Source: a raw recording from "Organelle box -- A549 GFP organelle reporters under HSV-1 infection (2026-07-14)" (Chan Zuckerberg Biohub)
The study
Live A549 human lung adenocarcinoma cells, each well carrying one GFP-tagged organelle marker, are left uninfected or infected with mCherry-tagged herpes simplex virus 1 (HSV-1) at MOI 3, and imaged on a spinning-disk confocal every 3 h.

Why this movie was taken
It is one field of an uninfected control well (B1), one of 16 control fields for this marker, for comparison with 32 infected fields (wells C1, D1). It was not chosen for what it shows and may be uneventful. Top left: GFP-tagged NCLN, an endoplasmic reticulum marker, as a maximum projection that may not span the cells' whole depth. Top right: label-free phase, one plane. Bottom left: the virus's mCherry channel, one plane; this well received no virus. Bottom right: Hoechst (DNA), one plane. Scale 0.351 µm per pixel. Seven frames, at 0, 3, 6, 9, 12, 15 and 18 h after virus was added to the infected wells. Cells can move, divide or detach unseen between frames. Fluorescence is shown with gamma 0.7 and fixed contrast; the brightest parts can saturate. Bleaching, drift and focus are not corrected.

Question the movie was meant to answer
Without virus, how do the ER marker, cell shape, nuclei and cell number behave over 18 h, and does any of it change?

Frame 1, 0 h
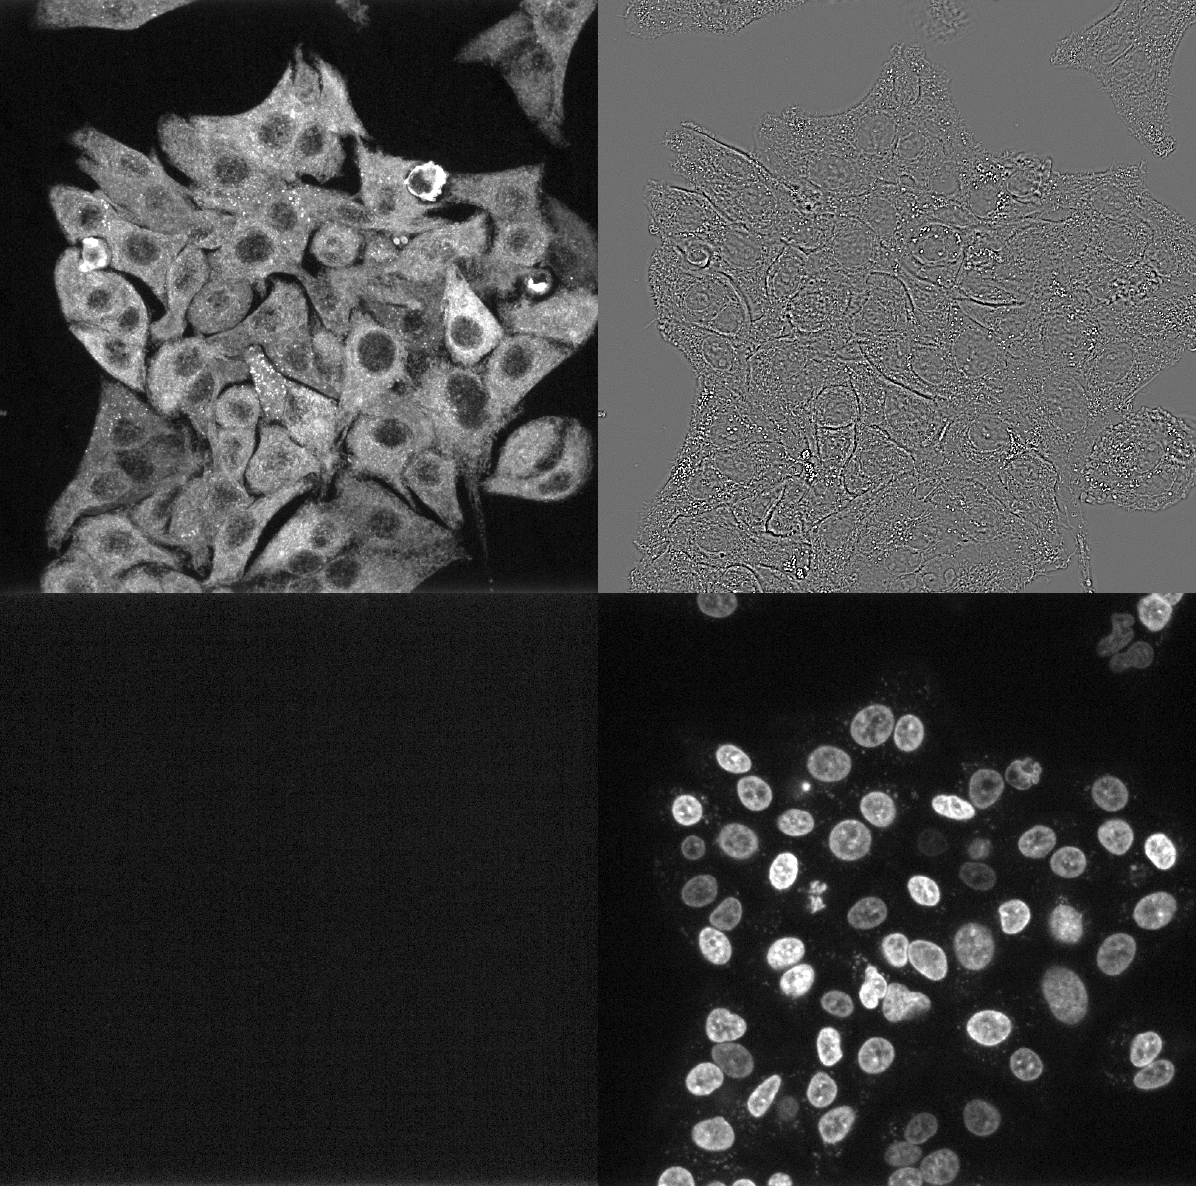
These A549 lung carcinoma cells grow as a cohesive epithelial island, and each carries GFP on NCLN (nicalin). In other work, NCLN is an ER membrane protein that, with NOMO and TMEM147, helps the translocon insert multi-spanning membrane proteins (PMC7505659). Its signal therefore reports the ER network and nuclear envelope, and how much NCLN each cell holds. HSV-1 remodels membranes and chromatin and rounds cells up; this uninfected well asks how much ER, shape and cell number change from growth, crowding and imaging alone.

At the start the population looks mostly healthy and is growing. NCLN fills the cytoplasm out to the spread cell edges and is excluded from nuclei, as expected for ER, with modest cell-to-cell differences in level. Some cells also hold bright puncta, perhaps lysosomes containing ER protein or autofluorescent material. About 70 nuclei are mostly smooth ovals with textured chromatin. One rounded cell inside the island has condensed, irregular chromosomes in a cleared centre, so it is probably in early mitosis. Three small, NCLN-bright cells have rounded up: one near the upper edge over a lumpy nucleus, one at the left edge over a small but smooth nucleus, and one at the right over almost no DNA. The last is probably dying; one frame cannot tell whether the other two are dying or only stressed. A compact, intensely Hoechst-bright dot is probably an apoptotic remnant. The mCherry channel shows no viral signal. Open substrate around the island leaves room to spread.

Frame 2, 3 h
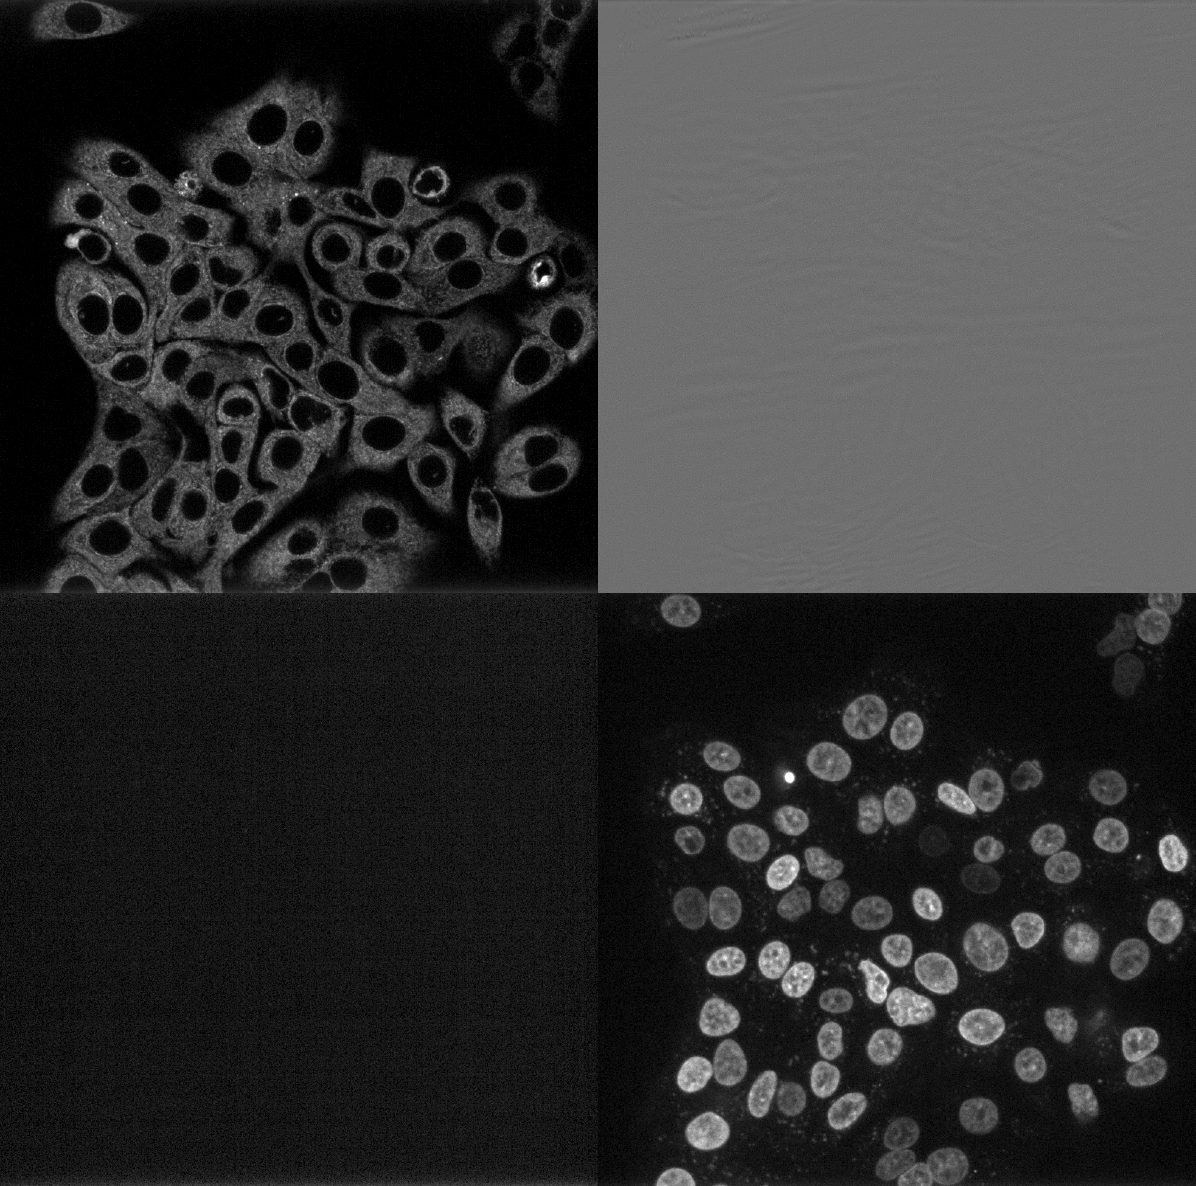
The epithelial island is intact and still cycling. Where the early mitotic cell sat, two small, fairly dim nuclei now lie side by side within NCLN-filled cytoplasm, so that cell has probably finished dividing. At the island's free edge, a very large nucleus is gone and two smaller, irregular nuclei occupy spindle-shaped cells near its place. This may be a second division, but the 3 h gap also allows migration.

Perinuclear NCLN signal falls to about a third and the spread margins fade, while nuclei become sharply hollow. GFP is probably sampled now mainly at nuclear height, missing the thin basal ER, so this is not evidence of ER loss or retraction; an uninfected field in another well shows no such dip at 3 h. The level reveals nuclear envelope rims and short NCLN-positive folds inside some nuclei, probably envelope invaginations common in cultured cells.

The bright rounded cells near the upper edge and at the right persist. At the left edge, the bright NCLN now forms a patch beside a larger, smooth, hollow nucleus, so that cell looks less like a dying one. The compact Hoechst-bright body seen at 0 h now coincides with a vesiculated NCLN remnant, supporting apoptosis. There is no viral mCherry, and phase is too defocused to judge shape.

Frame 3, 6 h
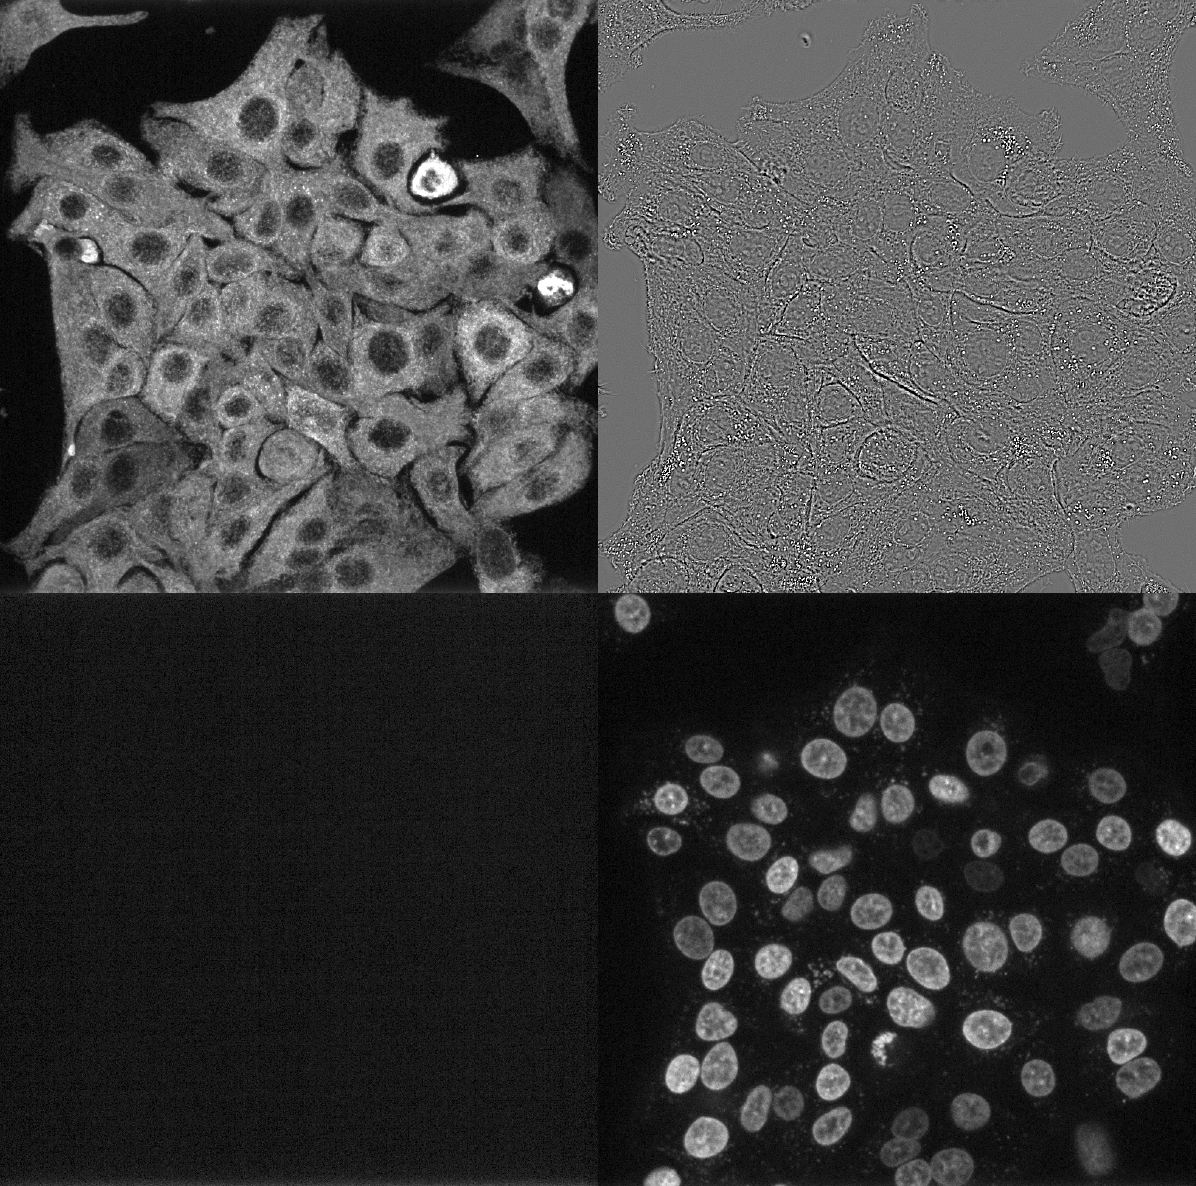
The uninfected island keeps cycling while staying well spread and cohesive. A cell deep inside it has entered mitosis since 3 h: its smooth oval nucleus is now a clump of condensed chromosomes, probably prometaphase or metaphase, and the cell has rounded against its neighbours. NCLN now spreads across this cell, though whether its nuclear envelope has dispersed into ER cannot be resolved.

At the free edge, the two irregular nuclei have become smoother and larger and their cells have spread, which supports a recent division.

NCLN again reaches ragged spread margins, and phase, now focused, confirms broad lamellae. This fits the earlier loss being a sampling effect, so the brighter signal and filled-in nuclei probably reflect more cell depth rather than ER synthesis. Phase-dense perinuclear granules are probably lipid droplets or lysosome-related vesicles.

The bright rounded cells near the upper edge and at the right persist, with faint or distorted DNA. At the left edge, the NCLN-bright patch now flanks a smooth, normal-sized nucleus, so that cell is probably alive. The vesiculated remnant no longer shows in NCLN, but a granular phase body and a blurred DNA spot remain close to its site, so the dead cell probably still adheres, largely outside the imaged depth.

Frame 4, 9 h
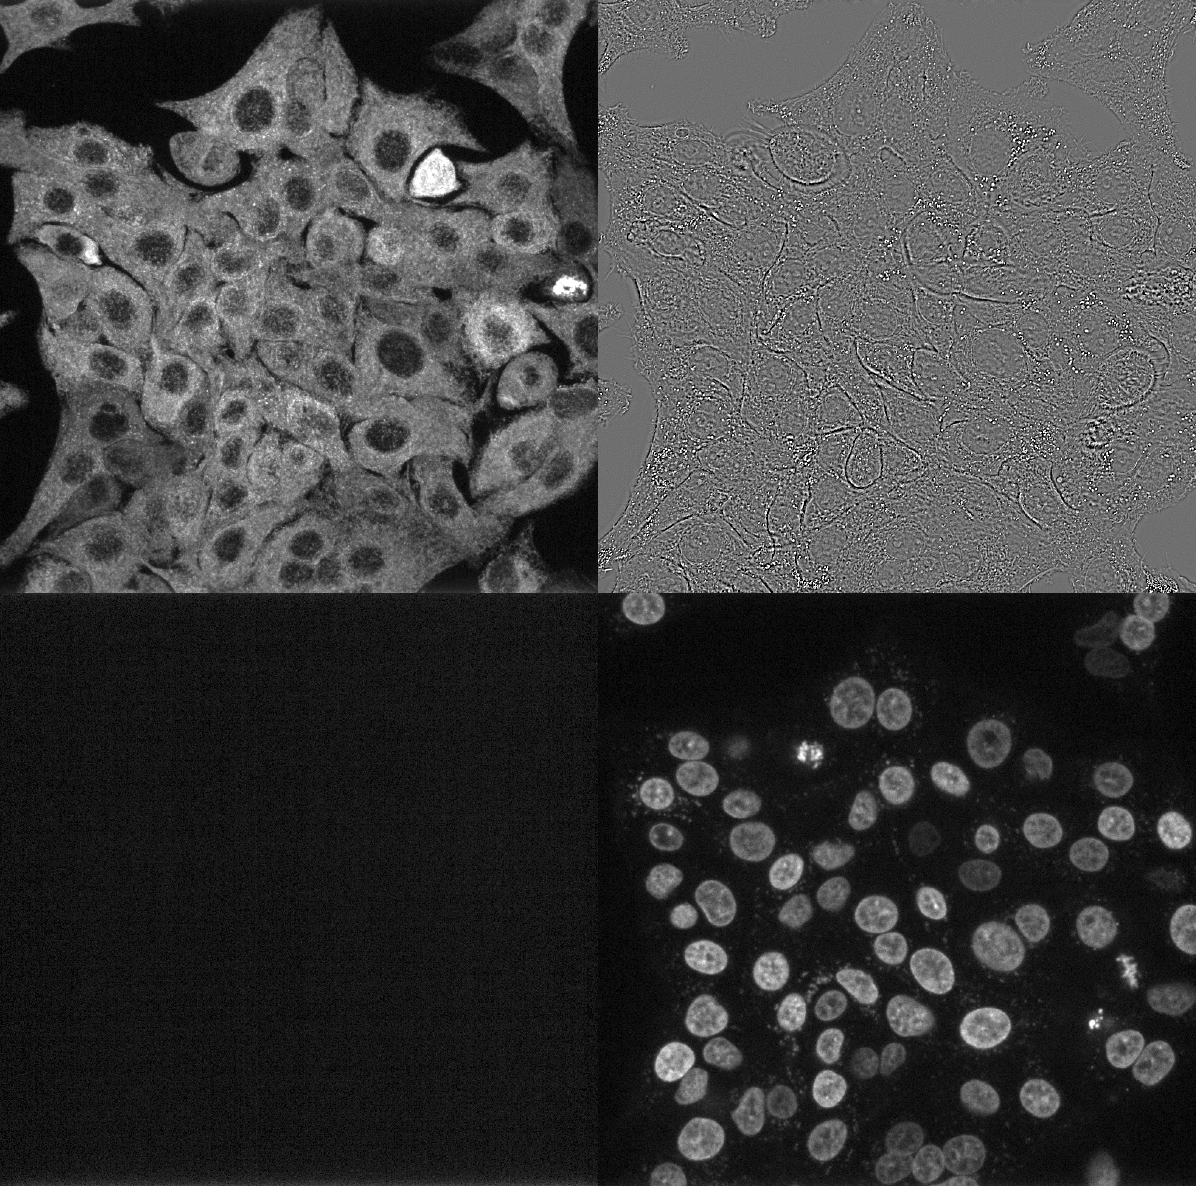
The uninfected island is adding cells. The mitotic cell deep in the island has divided: two small, dim nuclei now sit side by side in NCLN-filled cytoplasm. At the lower left free edge, one large nucleus in an NCLN-dim cell has been replaced by two smaller ones, each in a similarly dim cell. Further up the left edge, a second large, smooth nucleus has also given way to two smaller ones. Whole divisions probably fitted between frames, with the daughters sharing the mother's ER and NCLN level.

Two more cells have rounded up, plain in phase: one near the upper edge has clumped chromosomes (probably prometaphase), the other, toward the right, an edge-on plate (probably metaphase). NCLN fills both but drops over the chromosomes, to about half the surrounding level at the plate.

Death is sparse. Bright DNA fragments with a granular phase body lie in a gap without NCLN, close to where an oval nucleus lay at 6 h; they may be a new apoptotic remnant, though that nucleus could have moved and the fragments could be drifting debris. The bright cell near the upper edge is now polygonal over a smoother oval nucleus, so it is probably alive and NCLN-rich. Elsewhere NCLN distribution is stable, and no viral mCherry appears.

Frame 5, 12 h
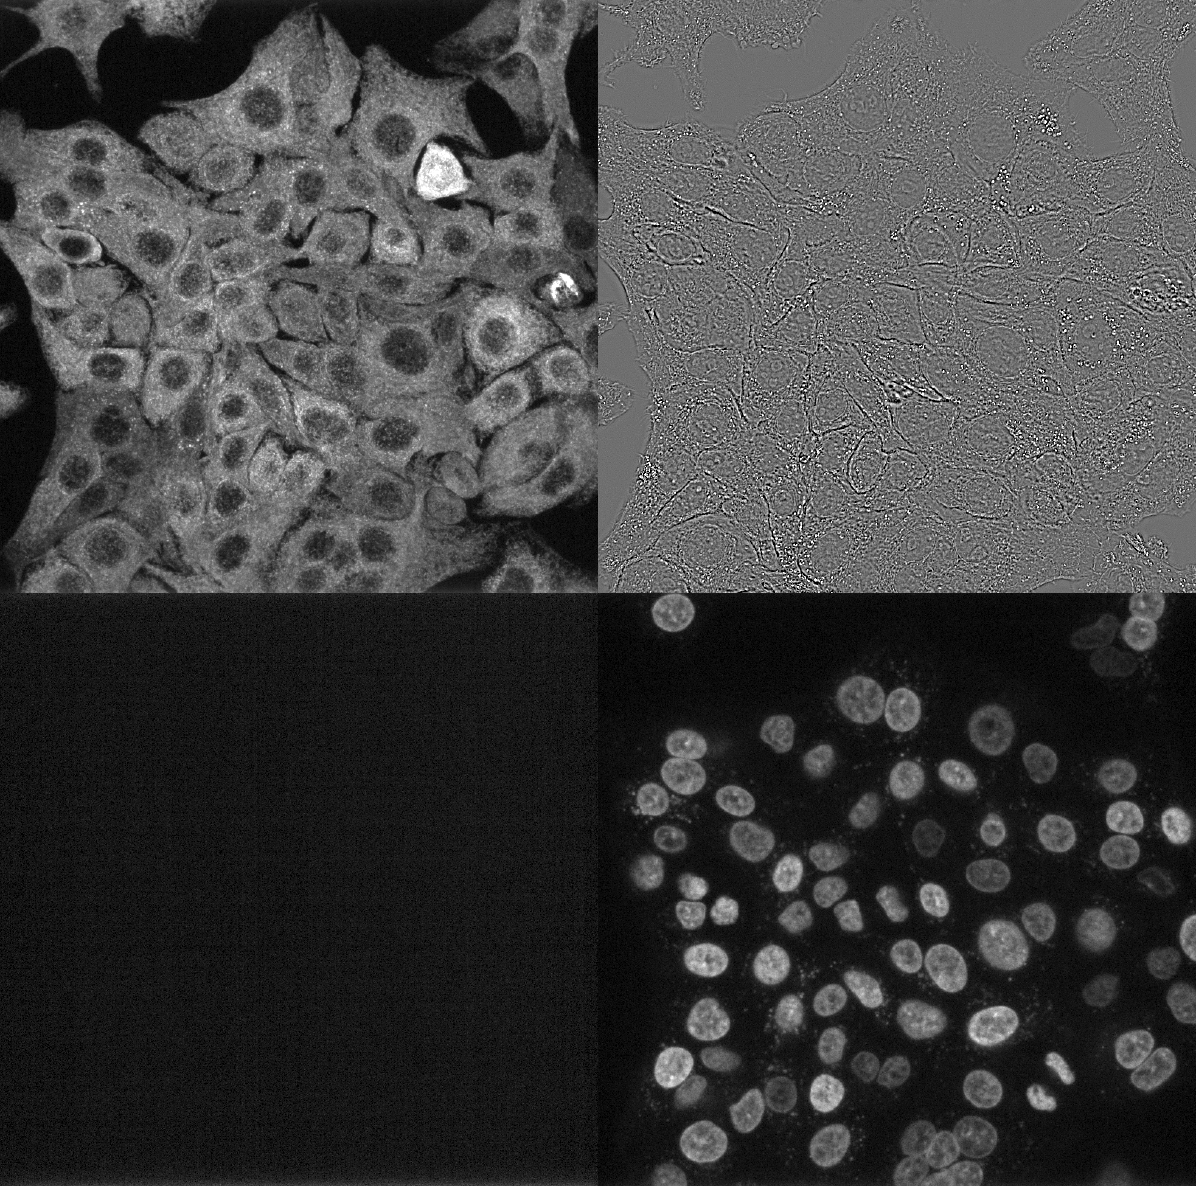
The uninfected island goes through a burst of divisions. Both cells caught in mitosis at 9 h have finished: the clumped chromosomes near the upper edge and the edge-on plate toward the right are each replaced by two smaller nuclei in separate NCLN-filled cells. Single large nuclei in the island's centre and near its left edge also give way to small, irregular pairs, so two more divisions probably fitted within the gap. Toward the lower right, two compact, bar-shaped DNA masses occupy small rounded cells where one interphase nucleus lay, probably daughters in telophase or just past it.

NCLN stays at similar levels in most daughters, as expected if they share the mother's ER, and neighbours remain cohesive.

The apoptotic-looking DNA fragments and their phase body have gone from their site, so they detached or drifted. The persistently bright rounded cell at the right has shrunken, vesiculated NCLN over faint, collapsed DNA, whereas the NCLN-rich polygonal cell keeps a smooth nucleus, supporting its viability. No viral mCherry appears.

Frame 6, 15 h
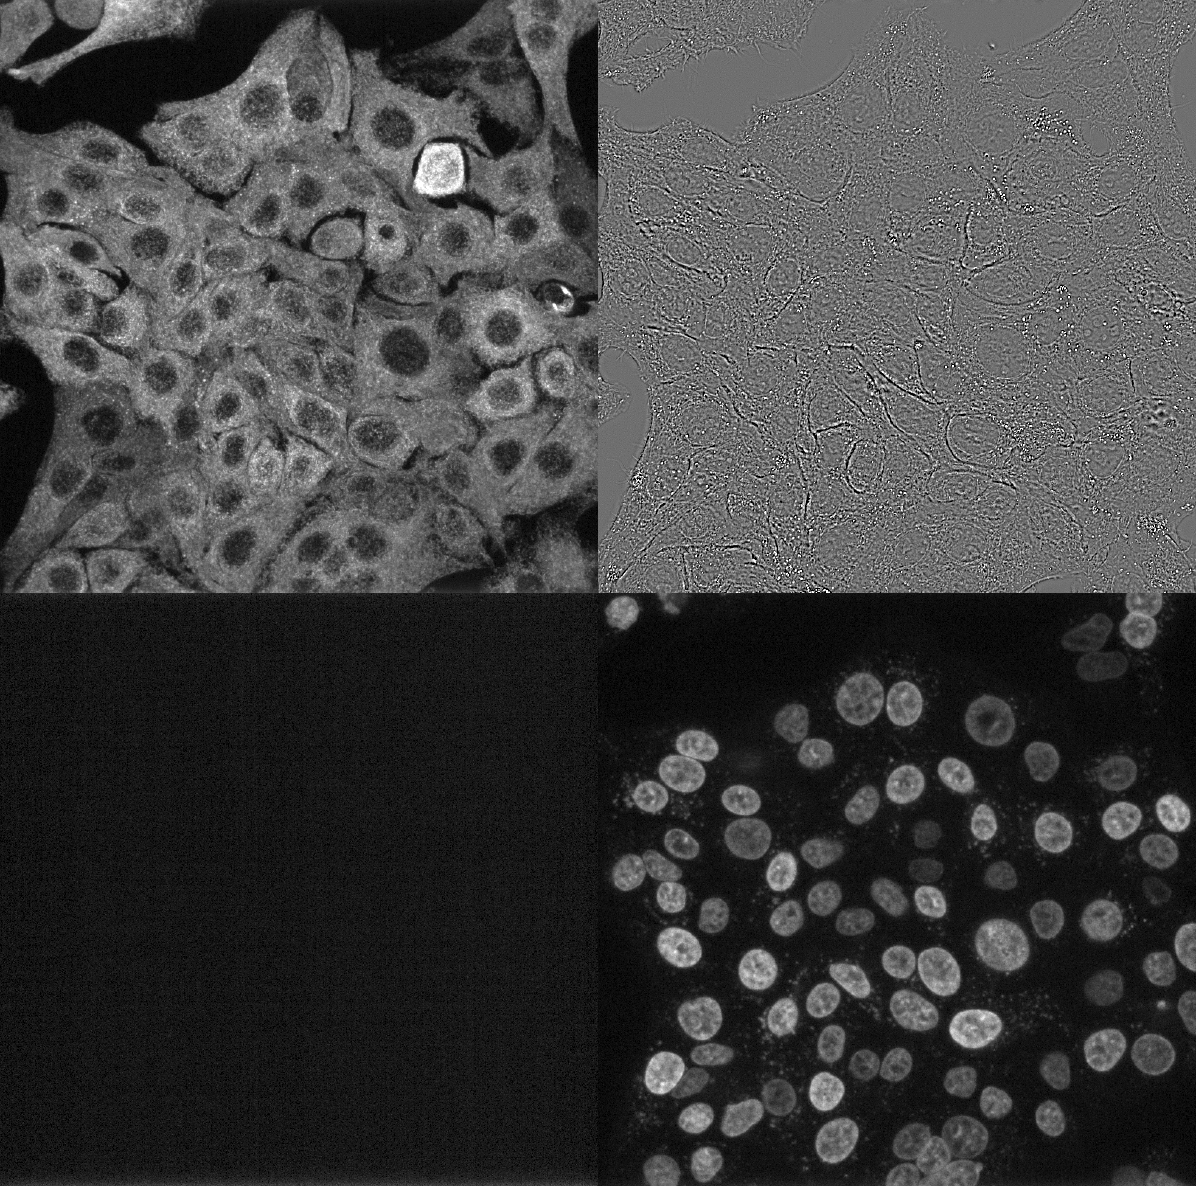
The uninfected island moves from mitosis into early interphase. The two bar-shaped DNA masses are gone, and two oval nuclei now occupy spread cells near their place, supporting the telophase call. The irregular daughter nuclei at the centre and left edge have become smoother and rounder, as expected when chromatin decondenses and the envelope refills by nuclear import.

Proliferation has not stopped. One large nucleus near the lower left, one near the lower right and probably one right of centre are each replaced by two smaller ones, so up to three divisions probably fitted within the gap, though migration could mimic some. In the separate upper-left group, a large smooth nucleus gives way to a smaller, coarse-textured one with another small one nearby, possibly a fourth. No clear condensed mitotic figure remains.

NCLN outlines nuclei in the newer cells and otherwise keeps its distribution and broad level, so growth has not visibly reorganised the ER. The NCLN-rich polygonal cell still looks intact, and the formerly rounded cell at the left edge is spread, with NCLN near its neighbours' level around a smooth nucleus. The dying cell at the right has shrunk to a bright crescent around a hollow, over faint DNA. No viral mCherry appears.

